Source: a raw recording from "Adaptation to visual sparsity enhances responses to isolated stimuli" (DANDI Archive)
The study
The authors image genetically targeted neurons of the motion-vision pathways in the optic lobe of living, head-fixed female Drosophila (2-7 days old) viewing light and dark patterns, and ask whether and how responses depend on stimulus sparsity, that is, whether contrast changes are rare and isolated or dense. The optic lobe is built of repeating columns serving neighbouring points of the visual field.

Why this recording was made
It is one of many, covering several cell types and flies, and was not chosen for what it shows. Mi1 neurons (ON-pathway medulla cells; R19F01 driver) express GCaMP6f, brighter when calcium rises. One optical plane. Top panel: fluorescence. Bottom panel: difference from each pixel's clip median (grey none, white brighter, black dimmer). First minute of 7 min; 195 frames, each averaging 4 raw frames, about 0.31 s apart (stated 13 frames/s; the file also gives a conflicting 3). Scale and orientation are not recorded. Stimulus identity and times are not recorded, so changes cannot be tied to a stimulus. Background subtracted and smoothed; bleaching not corrected. Large alignment jumps were undone in 10 raw frames; remaining whole-image jumps or paired black and white edges may be motion, speckle is photon noise, and faint stripes are stray stimulus light.

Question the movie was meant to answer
Does calcium in Mi1 neurons change during visual stimulation, where, when, and together or separately across the field?

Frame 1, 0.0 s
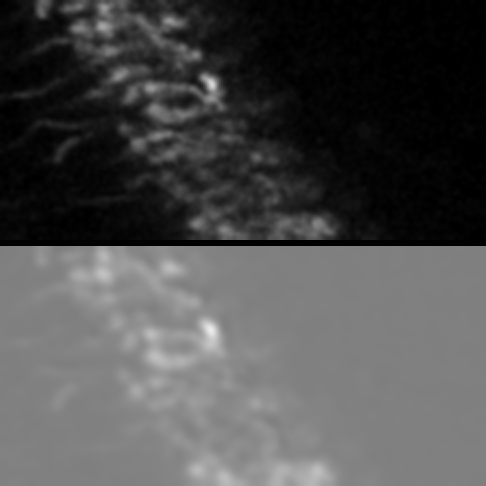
Mi1 neurons carry brightness-increase signals through the fly's medulla, with roughly one cell serving each column and so each point in visual space. In other work, light falling on a column reduces glutamate release from the lamina neuron L1, which relieves Mi1 of inhibition, with GABA receptors also contributing (PMC6845231). Mi1 then depolarises, calcium enters, and it excites T4, the first direction-selective cells of the ON pathway. GCaMP6f reports that calcium, with a decay of several tenths of a second, so frames 0.31 s apart can follow a response but not its fine timing. The experiment asks whether neighbouring columns respond separately or together, and whether sparse and dense contrast changes drive them differently.

Here the Mi1 arbors form an oblique band of varicose, looping branches, probably crossing several columns, while thin fibres leaving one side are probably neurites connecting to cell bodies. At this moment nearly the whole band is above its clip median, most strongly in the outer varicosity of a looped arbor, on the side away from the neurites, and in clusters at both ends of the band. Calcium may therefore be widely raised, but unbleached indicator at the start would also make the brightest branches exceed their median most. Later frames must show whether this elevation falls and returns, as activity would, or only fades.

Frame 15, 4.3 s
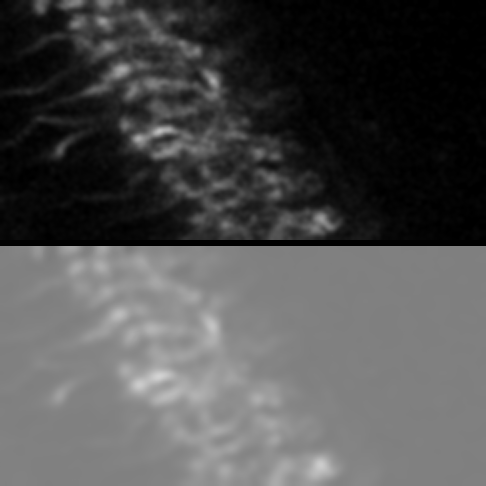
Mi1 calcium rises and falls in separate parts of the band at different times, so the activity is local as well as broad. By 0.6 s the looped arbor and its outer varicosity flare together, as branches of one cell or close neighbours would, and adjacent arbors rise less. Both then weaken while a strand toward one end of the band peaks near 1.5 s. Most arbors have dimmed by 2.2 to 3.7 s, a fall compatible with calcium clearance and GCaMP6f decay. By 4.0 s a short mid-band neurite has already brightened, and at 4.3 s the arbor next to the loop follows, as does a cluster at the opposite end, while the loop and its varicosity stay well below their peak.

This re-brightening rules out bleaching as the sole cause of the early elevation, although the band remains above its median and slow fading may contribute. Neighbouring columns are probably receiving brightness increases at different moments, but without stimulus times, spontaneous activity remains possible. Small focus shifts could exaggerate some differences, but the loop flares with its outline preserved, which favours calcium.

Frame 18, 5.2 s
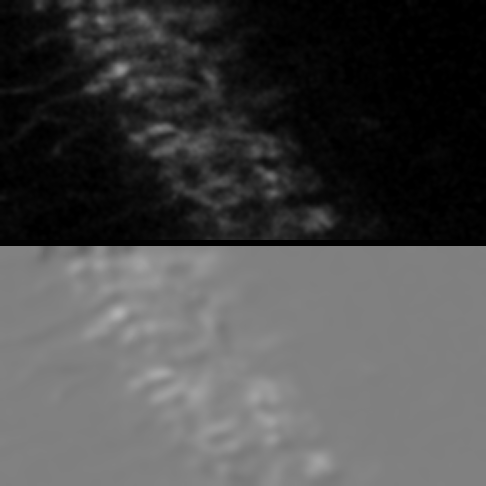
Mi1 neurons across the band go through a brief, largely shared calcium transient of uneven size. By 4.6 s most arbors brighten within one frame, with the largest gains in the tuft on the neurite side and the mid-band arbors, while the looped arbor rises less. Calcium then falls: the loop dims markedly by 4.9 s while the tuft stays relatively bright, and by 5.2 s the arbors have lost most of the rise but several are still clearly raised. A rise this quick with a slower fall fits calcium entry followed by clearance and GCaMP6f decay.

The shared timing suggests that many columns received input together, perhaps from a widespread brightness increase, or that a common spontaneous or state-related drive acted. The outermost cluster at the end away from the tuft was already bright at 4.3 s and gained relatively little, so local timing persists.

The near-return to median makes bleaching a minor part of the early elevation. The neurites fade with their arbors, as they should if calcium is clearing, although dark edges show that a small tissue shift exaggerates some of the final dimming.

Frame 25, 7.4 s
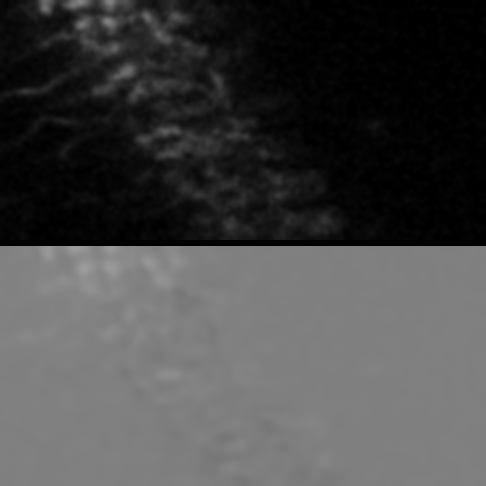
Mi1 calcium finishes falling across the band, rests, then rises again mainly at one end. The arbors lose most of their remaining elevation by 5.5 s and sit at or slightly below their medians from 5.8 to 6.8 s, as expected when input stops and calcium is cleared. The whole fall from 4.6 s took about a second. Below-median signal need not mean active inhibition, because the median itself includes active periods.

By 7.4 s the varicosities at the end of the band beyond the tuft brighten abruptly, while the opposite end stays near its median. Columns at that end are probably receiving a local brightness increase, though spontaneous activity remains possible. The neurites near the tuft also brighten and the arbors have shifted slightly, so a focus change may contribute to this rise.

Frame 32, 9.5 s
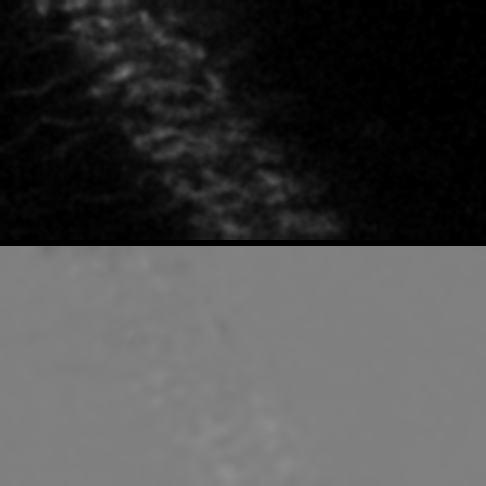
Mi1 calcium sweeps along the band from one end to the other, so columns are recruited in sequence. The end that began brightening at 7.4 s leads. By 7.7 s calcium is high from there through the tuft and looped arbors, while the far end has risen only modestly. At 8.0 s the far end flares as the earlier arbors start to fall. Decay keeps roughly the same order: the leading end is nearly back to its median by 8.9 s, the far end stays slightly raised to 9.2 s, and by 9.5 s little elevation remains. Calcium thus rises within one or two frames but takes over a second to clear.

Because columns map visual space, this order is what a bright edge moving across the field would produce; a travelling spontaneous event is also possible. The neurites brighten with their arbors, probably as depolarisation spreads into them.

The rise at 7.4 s now looks like the front of this sweep rather than an isolated local response or focus change.

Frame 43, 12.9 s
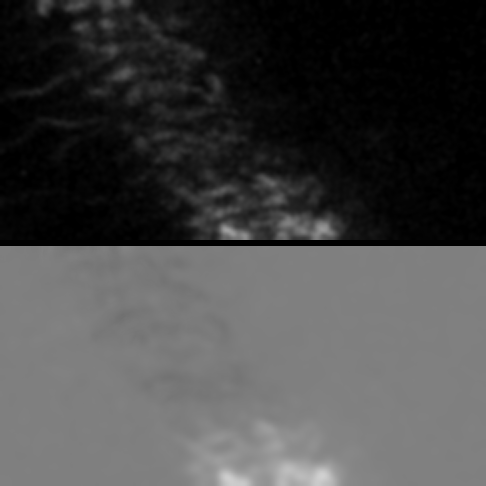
Mi1 calcium stays near baseline across most of the band for about three seconds, then surges only in the columns at the end that was last in the previous sweep. Between 9.5 and 12.6 s most arbors show only weak, patchy changes, and a faint rise beyond the tuft may be motion where branches cross the field edge. One local response stands out: around 12.0 s a cluster just inward from the active end, on the side opposite the neurites, roughly doubles its resting signal and then declines. By 12.9 s, two clusters at the active end, one on the neurite side and one across the band, brighten together, while arbors just inward rise less.

This steep gradient suggests that input has just reached those columns, or is confined to them. It could be the front of a brightness edge moving the opposite way, which later frames can test, or a local spontaneous event. The response at 12.0 s was probably a separate brightness increase in one column or a few, since it fell before the surge. Neurites change little, and most other arbors sit slightly below median, so a whole-field cause is unlikely; that slight dip could be surround inhibition, but a small focus shift would also explain it.

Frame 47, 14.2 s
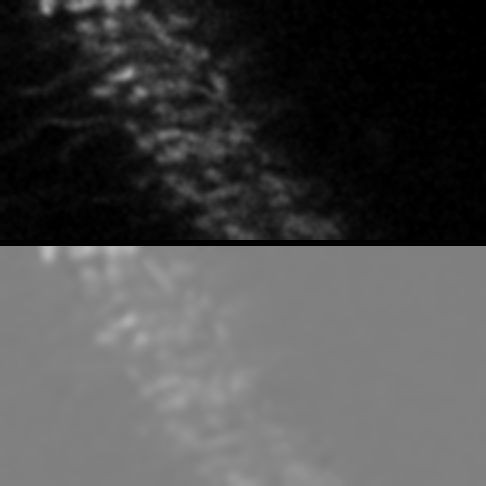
Mi1 calcium now sweeps along the band in the opposite direction to the earlier sweep, confirming that the surge at 12.9 s was a leading front, not a response confined to those columns. By 13.2 s calcium is high from that end through the middle and has risen about halfway to its peak in the looped arbor, while the opposite end is still at or slightly below its median. By 13.5 s the tuft and that opposite end flare as the first columns fall. Decay keeps the order: at 14.2 s the last-recruited end and the tuft remain among the most raised.

Each sweep crosses in about 0.6 s, and neurites brighten in step with neighbouring arbors, which argues against a focus change. Two opposite sweeps fit a bright edge crossing the field each way, though travelling spontaneous activity remains possible. Mi1 responding to both agrees with other work, in which direction selectivity first arises downstream in T4.

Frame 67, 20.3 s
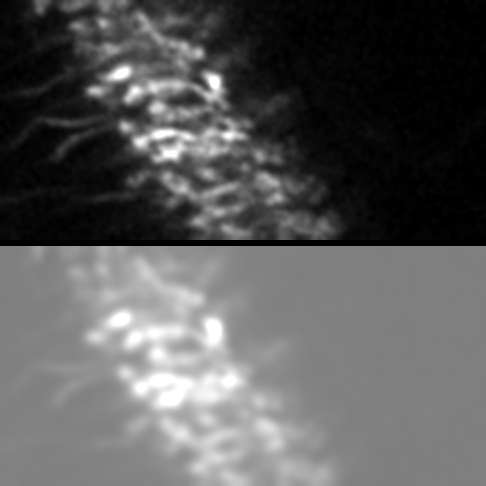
Mi1 calcium clears after the second sweep, stays low for about four seconds, then sweeps away from the tuft toward the end that led the second sweep. By 15.1 s most arbors are back near their medians. They remain there through 19.4 s, apart from a dip with softened outlines around 16.3 s that is probably a focus shift rather than inhibition.

At 19.7 s calcium begins to rise in the tuft, looped arbor and mid-band and, less, beyond the tuft, while the far end stays at rest. By 20.0 s the tuft and the arbors beyond it peak and the far end is only slightly raised. By 20.3 s the columns beyond the tuft are already falling, the looped arbor and mid-band clusters peak, and the far end surges. Neurites near the tuft peak at 20.0 s, before those of the mid-band arbors fade, so the excitation probably spreads through whole cells. A thin process on the side opposite the neurites, possibly an axon entering deeper medulla, brightens with the later columns.

This repeats the direction of the first sweep about 12 s after it, as a bright edge crossing the same columns again would, though a travelling spontaneous event remains possible.

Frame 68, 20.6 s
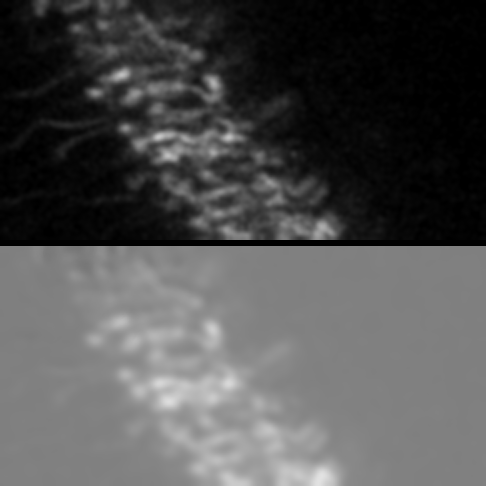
Mi1 calcium is already falling through the tuft, looped arbors and neurite-side mid-band clusters, while it still rises in the columns at the end that led the second sweep. There, the outermost cluster and a branch just inward gain signal between 20.3 and 20.6 s. Branch outlines stay crisp as the tuft and loop dim, so the fall is probably calcium clearance rather than lost focus.

The opposite end, which peaked first, fades to near its median, completing the order of a sweep away from the tuft: the late columns lag by one to two frames. A bright edge moving that way could do this; a single widespread input would need fixed delays running in the opposite order to those of the second sweep, so it is less likely. Travelling spontaneous activity remains possible.

Neurites fade with their arbors, but the thin process on the opposite side fades more slowly, perhaps because calcium clears more slowly there or because it belongs to later-recruited columns.

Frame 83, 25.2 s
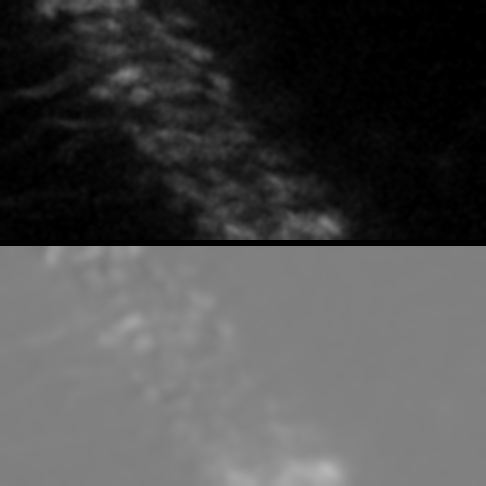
Mi1 calcium clears from the large transient within about a second, stays low for roughly three seconds, then begins to rise again at the end that led the second sweep. By 21.5 s most arbors are near their medians, with a small residue around the tuft and the opposite end, and by 22.2 s nearly all are at baseline. The thin process on the side away from the neurites has also faded by 21.5 s, so any slower clearance there was brief.

The changes at 22.8 and 24.6 s are paired bright and dark edges along the branches, meaning tissue movement rather than calcium. By 25.2 s the outermost clusters at the active end brighten clearly, while mid-band arbors barely rise. This resembles the front at 12.9 s, so a brightness edge may be entering those columns again, though local or spontaneous activity is possible. The weaker gain around the tuft and opposite end is less certain, because branches there are shifted and blurred.

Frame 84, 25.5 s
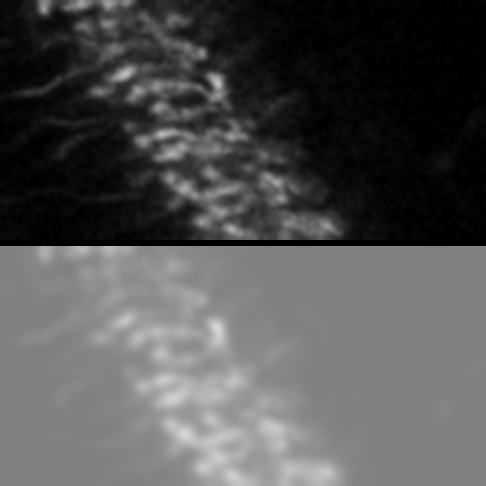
Mi1 calcium spreads from the end that led the second sweep into the mid-band and looped arbors within one frame, so the rise at 25.2 s was probably the front of another sweep in that direction. The mid-band arbors, near their medians a moment ago, are now strongly raised. The loop and its outer varicosity brighten too, while the leading clusters climb further and are still the most raised or close to it. Arbors beyond the tuft rise least, as expected if excitation is only now reaching them.

The branches also return to sharp focus, which exaggerates the jump. Refocusing alone should only restore baseline, though, and these arbors sit well above their medians, so most of the gain is probably calcium. The thin process opposite the neurites faintly reappears, consistent with excitation spreading through whole cells.

A bright edge crossing these columns would explain the order, as could a widespread input with local delays or spontaneous activity. Whether the weaker end peaks next will help decide.

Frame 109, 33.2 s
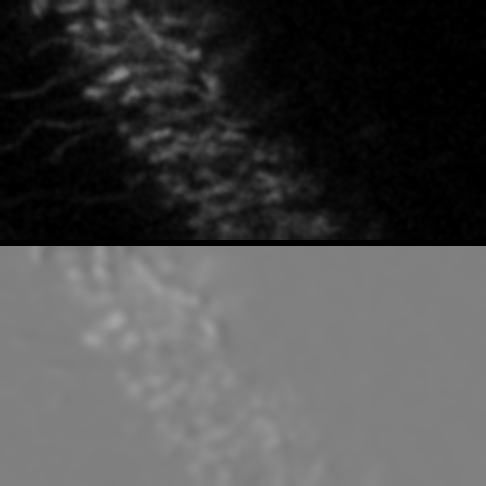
Mi1 neurons complete one sweep, respond locally in a narrow stripe, then sweep again the other way. At 25.8 s the tuft and the arbors beyond it peak while the columns that led are already well down, so the earlier front did cross toward the tuft. By 26.8 s the leading end is back at its median, while the mid-band cluster, the tuft and a strand beyond it keep a small residue.

At 29.5 s a narrow set of mid-band arbors brightens across the band's width while arbors on either side stay much dimmer. The tissue has shifted, which adds dark edges, but the stripe stands out among arbors that moved with it. One column, or a few, probably received a local brightness increase.

Calcium creeps up in the tuft and loop from about 31.4 s. At 32.0 s it is high from beyond the tuft through the loop and mid-band, while the far end is barely raised. At 32.3 s the far end surges as the columns beyond the tuft start to fall, so this is a sweep away from the tuft, again about 12 s after the last one in that direction. Neurites brighten with their arbors. By 33.2 s only a weak band-wide residue remains. A bright edge crossing each way would explain both sweeps, though travelling spontaneous activity remains possible.

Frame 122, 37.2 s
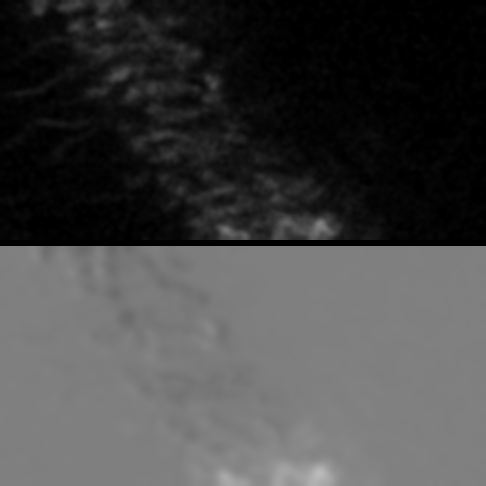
Single columns, or small groups of them, now take turns being active, a different regime from the sweeps. At 33.5 s a narrow stripe of mid-band arbors rises from the neurite side to the opposite side; it is still bright at 33.8 s, and by 34.5 s it has mostly cleared. At 35.1 s the loop's outer varicosity and the branches level with it brighten, then fall by 36.0 s. After a near-baseline pause, the end that led the second sweep flares at 37.2 s, again on both sides of the band, while the rest sits at or slightly below median, partly from a small tissue shift.

Mi1 is known to arborise in several medulla layers (M1, M5 and M9/10; PMC6845231), so joint brightening across the band's width probably reflects one cell's layered arbors sharing calcium entry. The stripe lies in the same columns as the one at 29.5 s. The jumps between places and the pauses suggest sparse local brightness increases, though spontaneous events remain possible; the 37.2 s rise could instead start another sweep.

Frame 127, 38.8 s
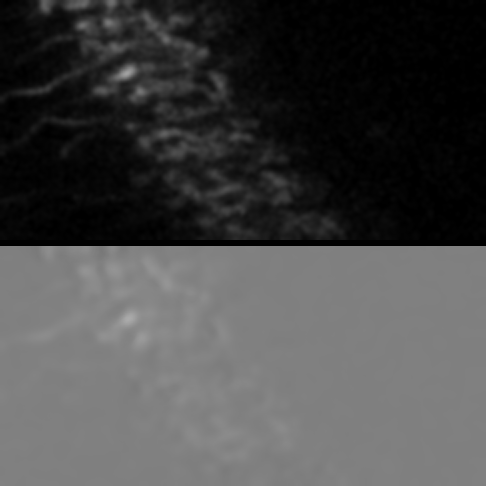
Mi1 calcium completes another full sweep, starting from the end that flared at 37.2 s, so that flare was a sweep front and not another isolated column. By 37.5 s calcium is high from that end up to the looped arbor, while the tuft beside it and everything beyond remain at or below median, a boundary probably about one column wide. By 37.8 s the tuft and far end surge as the leading end falls. Neurites follow the same order, mid-band fibres first and those near the tuft a frame later, as expected if each cell's depolarisation reaches its own neurite. Clearance takes about a second; at 38.8 s the residue is strongest in the tuft, the last-recruited end and their neurite.

Fronts from this end came near 12.9, 25.2 and 37.2 s, crossing in about 0.6 s where resolved. Such regularity favours a repeated moving bright edge over spontaneous activity, though stimulus times are unknown.

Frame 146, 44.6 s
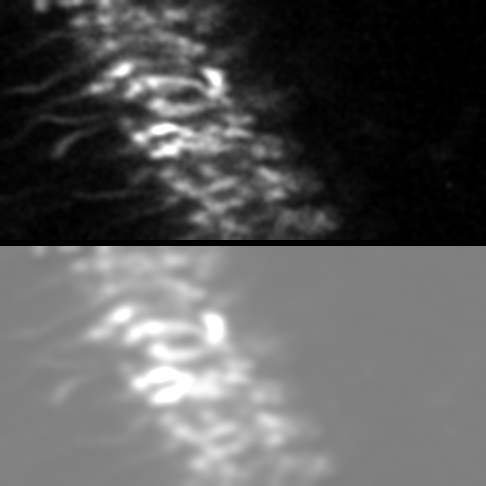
Mi1 neurons rest near baseline, respond in what looks like one column, then start a sweep away from the tuft. Calcium from the last sweep has cleared from the arbors by 39.7 s; two neurites near the tuft brighten briefly around 40.0 s without their arbors, perhaps because a small shift brought the fibres into the plane. At 42.8 s a ring-shaped arbor just inward from the end that led that sweep flares with a separate cluster across the band, while branches on either side stay near or below median. Both have fallen to near baseline by 43.7 s. The paired arbors are probably two layers of one Mi1 cell, excited by a brightness increase confined to its column.

At 44.0 s calcium starts to rise from beyond the tuft to the mid-band. At 44.3 s the arbors beyond the tuft peak while the far end is still only slightly raised. By 44.6 s they have begun to fall, the mid-band cluster and looped arbor peak, and the far end is climbing, with its outermost cluster least raised. The short mid-band neurite brightens most, matching its strongly active arbors. The first sweep began at 7.4 s, and sweeps in the same direction followed near 20.0, 32.0 and now 44.3 s, about 12 s apart, as the opposite fronts are. A repeating stimulus, probably an edge alternating direction, therefore looks likelier than spontaneous activity.

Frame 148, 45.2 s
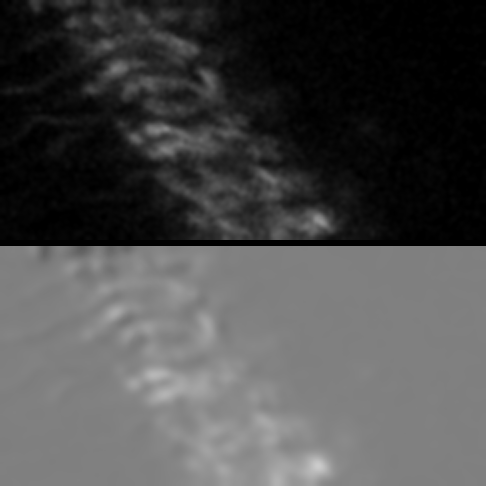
Mi1 calcium reaches its last columns as the others clear, completing the sweep away from the tuft, toward the end that leads the opposite sweeps. By 44.9 s the outermost cluster at that end, on the side opposite the neurites, gains signal and arbors just inward hold theirs, while the tuft and loop have already dimmed sharply. The mid-band cluster falls more slowly. At 45.2 s the outermost cluster remains the most raised, the mid-band keeps a clear residue, and columns beyond the tuft are close to median.

This repeats the order at 20.0 to 20.6 s and in the first sweep, supporting a bright edge that alternates direction; widespread input with fixed local delays is less likely, because other sweeps reverse the order. The neurites fade with their arbors, as expected when depolarisation ends. A small tissue shift by 45.2 s probably explains the dark edges beyond the tuft, and slight blurring may exaggerate the fall.

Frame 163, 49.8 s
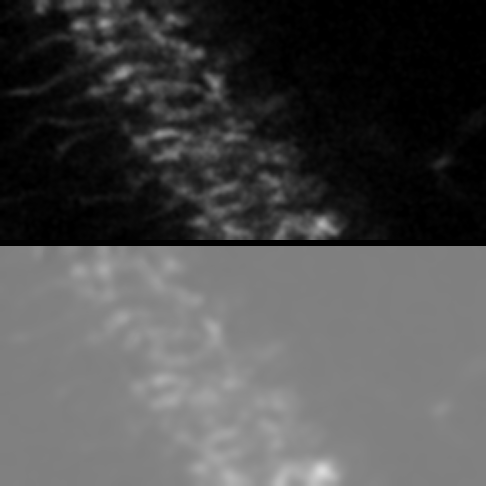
Mi1 calcium clears, stays low for about three seconds, rises weakly and locally around the tuft, then begins a new surge led by the far end. By 46.2 s the arbors are near their medians, and from 46.8 to 48.3 s they sit level with or slightly below them. That is probably resting calcium, since the median includes active periods. At 48.9 to 49.2 s the tuft and the arbors beyond it rise by about half their resting signal, with a smaller gain at the far end, while the mid-band stays low; by 49.5 s this has largely subsided. At 49.8 s calcium is raised throughout, but by far the most in the outermost cluster at the end that led the second sweep. Branches stay sharp, so refocusing cannot explain this pattern. A faint process opposite the neurites also appears, perhaps an axon being excited.

Earlier fronts from that end, near 12.9, 25.2 and 37.2 s, predicted one about now, so this is probably the next sweep toward the tuft, caught with its leading columns ahead. The weaker rise at 49.2 s came and went first, so it was probably a separate local response. The next frames can test the direction, and spontaneous activity remains possible.

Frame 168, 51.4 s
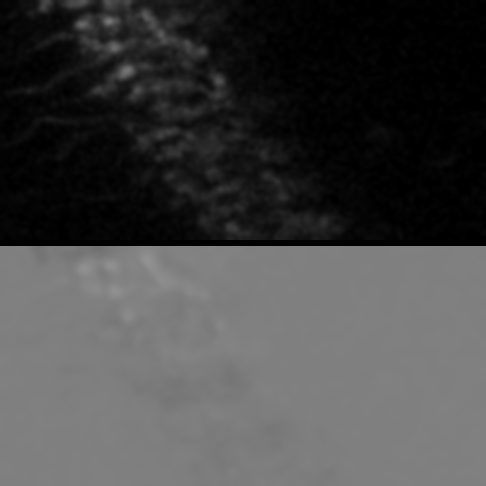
Mi1 calcium completes a sweep toward the tuft and the columns beyond it, led by the outermost cluster that was brightest at 49.8 s. By 50.2 s the mid-band, looped arbor and tuft surge while that cluster has started to fall. By 50.5 s arbors beyond the tuft peak as the mid-band dims. Clearance keeps this order, leaving only a weak residue beyond the tuft by 51.4 s, with the mid-band slightly below median, probably at rest.

The short mid-band neurite peaks at 50.2 s and those near the tuft at 50.5 s, matching their arbors. The thin process well beyond the band on the opposite side fades early, so it probably belongs to the leading columns.

This sustains the roughly 12 s repeat and the alternation of direction, favouring a bright edge crossing the field each way.

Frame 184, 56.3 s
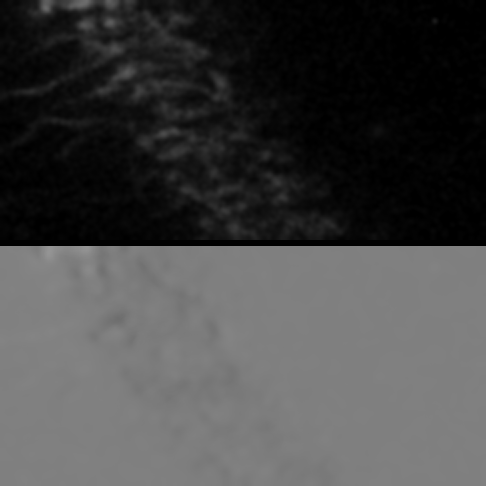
Mi1 neurons clear the last calcium of the sweep and then rest for more than four seconds. The residue in the columns beyond the tuft is almost gone by 51.7 s. From then to 56.3 s, arbors across the band sit level with or slightly below their medians, probably at resting calcium, since the median includes active periods. The one brief exception is at 54.5 s, when the mid-band arbors rise weakly for a single frame, perhaps a small local response in the columns that formed a stripe at 29.5 and 33.5 s.

The outermost varicosities beyond the tuft, at the edge of the field, are slightly bright at 56.3 s, but no more than at 54.2 s, when no event followed; branches moving across the field edge explain this better than calcium. The tuft, loop and mid-band remain at baseline. Sweeps away from the tuft have recurred about every 12 s, the last near 44.3 s, so if a repeating edge drives them the next is due now, but these columns give no sign of it yet.

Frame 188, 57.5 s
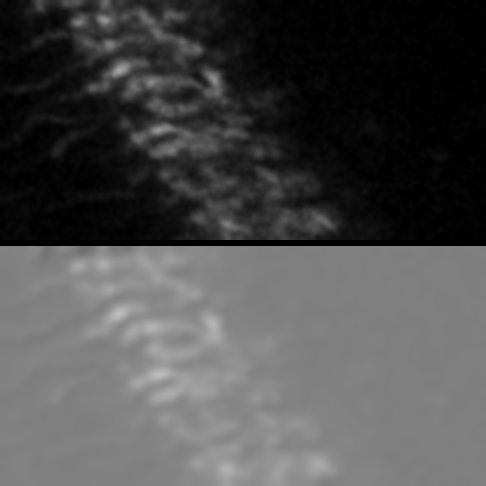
Mi1 calcium sweeps from beyond the tuft to the opposite end, starting abruptly after the quiet at 56.3 s. By 56.6 s calcium is high in the first columns, the tuft and the looped arbor. It is only starting to rise just past the mid-band cluster, and the last columns remain near their medians. The front cuts across the band's full width, as expected if each column's layered arbors are excited together. By 56.9 s the last columns flare and the mid-band peaks while the first columns fall.

The outermost of the last columns hold their peak to 57.2 s, while calcium elsewhere has already dropped; by 57.5 s a band-wide residue remains, so clearance is slower than recruitment and blurs the order. The short mid-band neurite peaks at 56.6 s, a frame before its nearest arbors, so it may belong to an earlier-recruited column.

The sweep comes 12 s after the last one this way, favouring a repeating bright edge over spontaneous activity.

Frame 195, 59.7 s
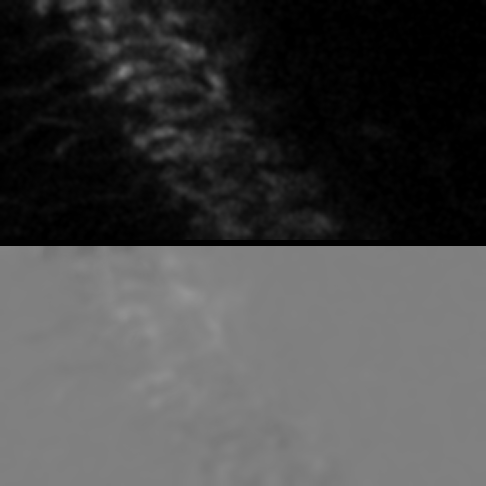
Mi1 calcium clears first in the columns recruited last by the sweep, while the tuft, looped arbor and mid-band cluster stay raised about a second longer. By 58.2 s the last-recruited end is close to its median. Around that time the strand just beyond the loop, on the side opposite the neurites, gains signal instead of fading, and the short mid-band neurite brightens. The strand and loop are still clearly raised at 59.1 s. The mid-band cluster recovers modestly at 59.4 s, before all these arbors drop together to a weak residue at 59.7 s.

This reverses the decay order expected from the sweep and outlasts the roughly one-second clearance seen before. A few columns were therefore probably re-excited by weaker, local brightness increases, as in the sparse episodes at 33.8 to 36.0 s, although spontaneous activity is possible. Softened outlines at 58.5 s mean that the apparent dip and recovery may partly be a focus shift, but the strand's persistence suggests real calcium.

